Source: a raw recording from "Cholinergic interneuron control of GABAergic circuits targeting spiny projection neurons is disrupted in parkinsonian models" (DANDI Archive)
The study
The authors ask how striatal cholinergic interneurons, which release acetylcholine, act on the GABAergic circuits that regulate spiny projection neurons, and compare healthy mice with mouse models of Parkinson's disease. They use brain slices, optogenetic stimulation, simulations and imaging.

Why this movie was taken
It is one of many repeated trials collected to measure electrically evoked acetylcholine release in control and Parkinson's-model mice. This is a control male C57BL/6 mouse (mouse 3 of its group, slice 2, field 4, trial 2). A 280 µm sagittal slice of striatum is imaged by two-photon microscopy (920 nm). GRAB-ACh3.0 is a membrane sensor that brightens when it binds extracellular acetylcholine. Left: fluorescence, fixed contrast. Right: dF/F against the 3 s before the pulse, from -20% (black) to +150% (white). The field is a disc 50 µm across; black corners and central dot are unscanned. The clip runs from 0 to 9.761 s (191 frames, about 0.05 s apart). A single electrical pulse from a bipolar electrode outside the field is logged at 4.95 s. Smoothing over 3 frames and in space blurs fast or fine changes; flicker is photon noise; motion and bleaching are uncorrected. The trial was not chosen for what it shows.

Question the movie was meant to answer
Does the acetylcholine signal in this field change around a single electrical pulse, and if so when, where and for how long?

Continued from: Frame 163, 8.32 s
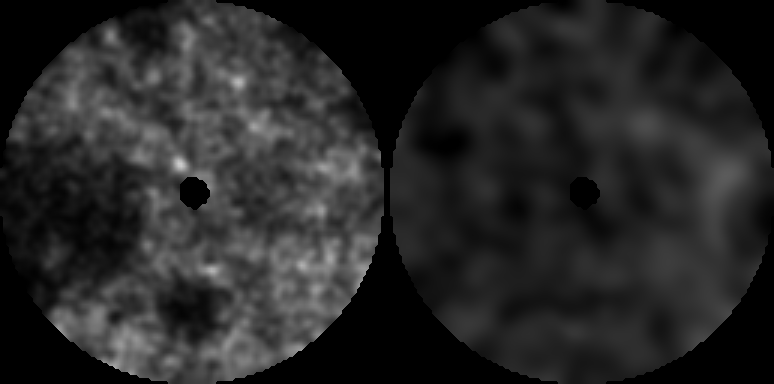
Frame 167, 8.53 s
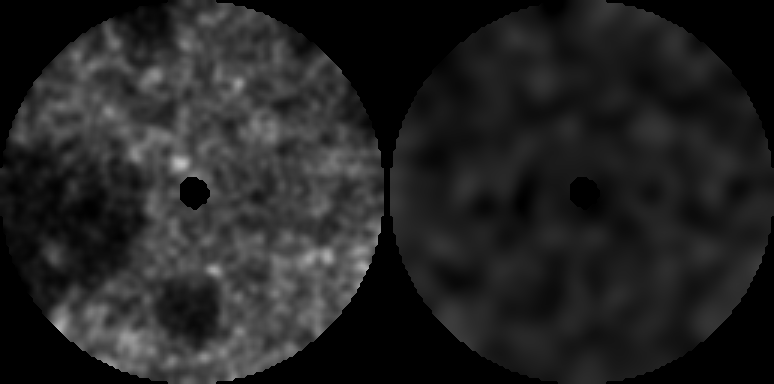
Acetylcholine returns to its resting level in the neuropil near the rim, so the small rise was a brief local transient. GRAB-ACh3.0 holds just under 30% dF/F in the crescent at 8.37 s without growing, then breaks into weaker patches of about 15% by 8.43 s and merges with the flicker by 8.48-8.53 s. The weaker lift in the neuropil below fades alongside it, with no front spreading into the rest of the field.

The crescent fell with a time constant of roughly 0.12 s, as quickly as the patches at 1.13 s. The residue at 8.43 s shares no smoothed data with the first lift at 8.27 s, so a single noisy frame cannot explain both. The dark profiles hold their positions and the dip beside the large one is gone by 8.43 s, which argues against a tissue shift. Spontaneous release from part of a cholinergic arbor, cleared by acetylcholinesterase and diffusion, is therefore the likeliest explanation, as at 1.13 s, although the movie does not show which axon fired or whether it spiked.

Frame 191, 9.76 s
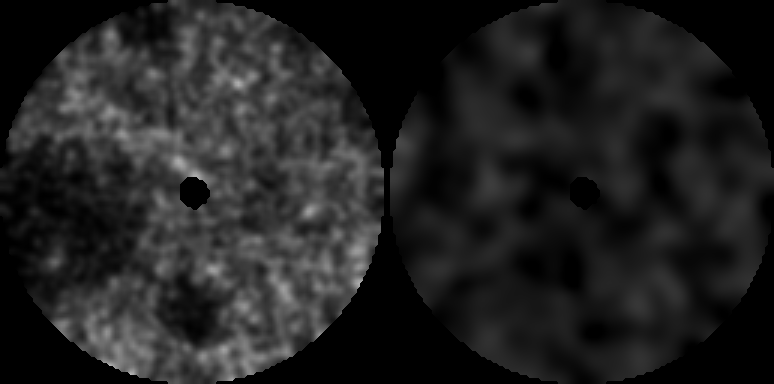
Acetylcholine stays at its resting level to the end of the recording, about 4.8 s after the pulse. GRAB-ACh3.0 remains at or a few percent below zero dF/F, and the crescent near the rim does not light up again. The lifts and dips are stronger at 9.76 s but scattered in both directions, probably because the last frame has fewer neighbours to smooth with, so they do not suggest release. The shortfall still shows no recovery, deepening slowly to about 2-3% in continuation of the decline seen before the pulse, which favours bleaching or drift over a firing pause.

In this trial, then, one pulse raised acetylcholine almost synchronously across the neuropil. The signal peaked near 80% dF/F on average, above 110% in places, within about 0.1 s, halved in roughly another 0.15 s, was within 5% of baseline by about 0.65 s and reached it by about 0.85 s. Brief release from many varicosities, then hydrolysis by acetylcholinesterase and diffusion, explains this most simply, although the sensor's own kinetics shape the time course. The small local rises at 1.13 and 8.3 s are real fluorescence transients and probably spontaneous release, though their source is not shown.

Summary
Striatal cholinergic interneurons supply dense axons whose many varicosities release acetylcholine, which acetylcholinesterase and diffusion then remove. GRAB-ACh3.0 in the neuropil's membranes reports the balance between the two. Until 4.83 s acetylcholine stayed near its resting level, apart from two small patches that rose at 1.13 s and mostly faded within about 0.2 s. Around the logged pulse at 4.95 s it rose almost together across the neuropil, from about 20% dF/F centrally at 4.88 s to about 75-85% on average, locally above 110%, at 4.98 s. The pulse probably fired many cholinergic axons at once. The centre was falling by 5.03 s and the whole neuropil by 5.09 s. The signal fell to roughly 20% by 5.29 s, to 5% by 5.60 s and to baseline by about 5.8 s, along a near-exponential course with a time constant of about 0.19 s. That fits brief release followed by clearance, with sensor unbinding shaping the tail. Acetylcholine then stayed near rest until 9.76 s, except for a local rise at 8.27-8.43 s.

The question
Yes: the acetylcholine signal rises steeply around the pulse. The rise is first visible at 4.88 s, just before the logged time, because smoothing pulls later light backward; it is consistent with an onset within one frame of the pulse. It peaks near 80% dF/F averaged over the neuropil at 4.98-5.03 s, roughly halves by 5.15 s, is within 5% of baseline by 5.60 s and reaches it by about 5.8 s, some 0.85 s after the pulse. It fills the sampled neuropil; the large dark profile and the rounded ones respond less, partly because the dF/F map damps dim tissue. The movie answers clearly whether, where within this disc and roughly how long. It answers only partly on exact onset, release duration and spread beyond 50 µm. One trial cannot prove causation or show whether action potentials were needed.

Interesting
1. Small patches rose by about 40-50% dF/F at 1.13-1.18 s and 30-37% at 8.32 s, then decayed with time constants near 0.1 s. Both exceed the flicker clearly, and five other trials show nothing as strong, so they are real fluorescence transients with high confidence at 1.13 s and moderate confidence at 8.32 s. Spontaneous release from parts of cholinergic arbors is the likeliest cause, with moderate confidence; in slices, firing one cholinergic interneuron repeatedly gives reliable GRAB-ACh3.0 signals (PMC10611775). Counting such events in unstimulated recordings, with and without tetrodotoxin or with an acetylcholine-insensitive sensor, would test this.

2. The rim lagged the centre in both rise and fall. Scan timing is the likely cause, with fairly high confidence: the first lift is even out to about 15 µm and absent beyond 18 µm, and a similar rim lag recurs in five other trials. Outward diffusion or later recruitment of outer axons is less likely. Reversing the scan or using line scans, with per-pixel timestamps, would separate these.

3. After 5.86 s the signal sat at or a few percent below zero without clear recovery, ending near -2%. A similar slow decline ran before the pulse, from about +4% to -1%, so bleaching or drift is likelier than a firing pause that lowers tonic acetylcholine, with moderate confidence. No-pulse trials would measure drift; cell-attached recording from cholinergic interneurons during imaging would reveal a pause, and a muscarinic antagonist such as scopolamine, which blocks the sensor, would expose any tonic signal.

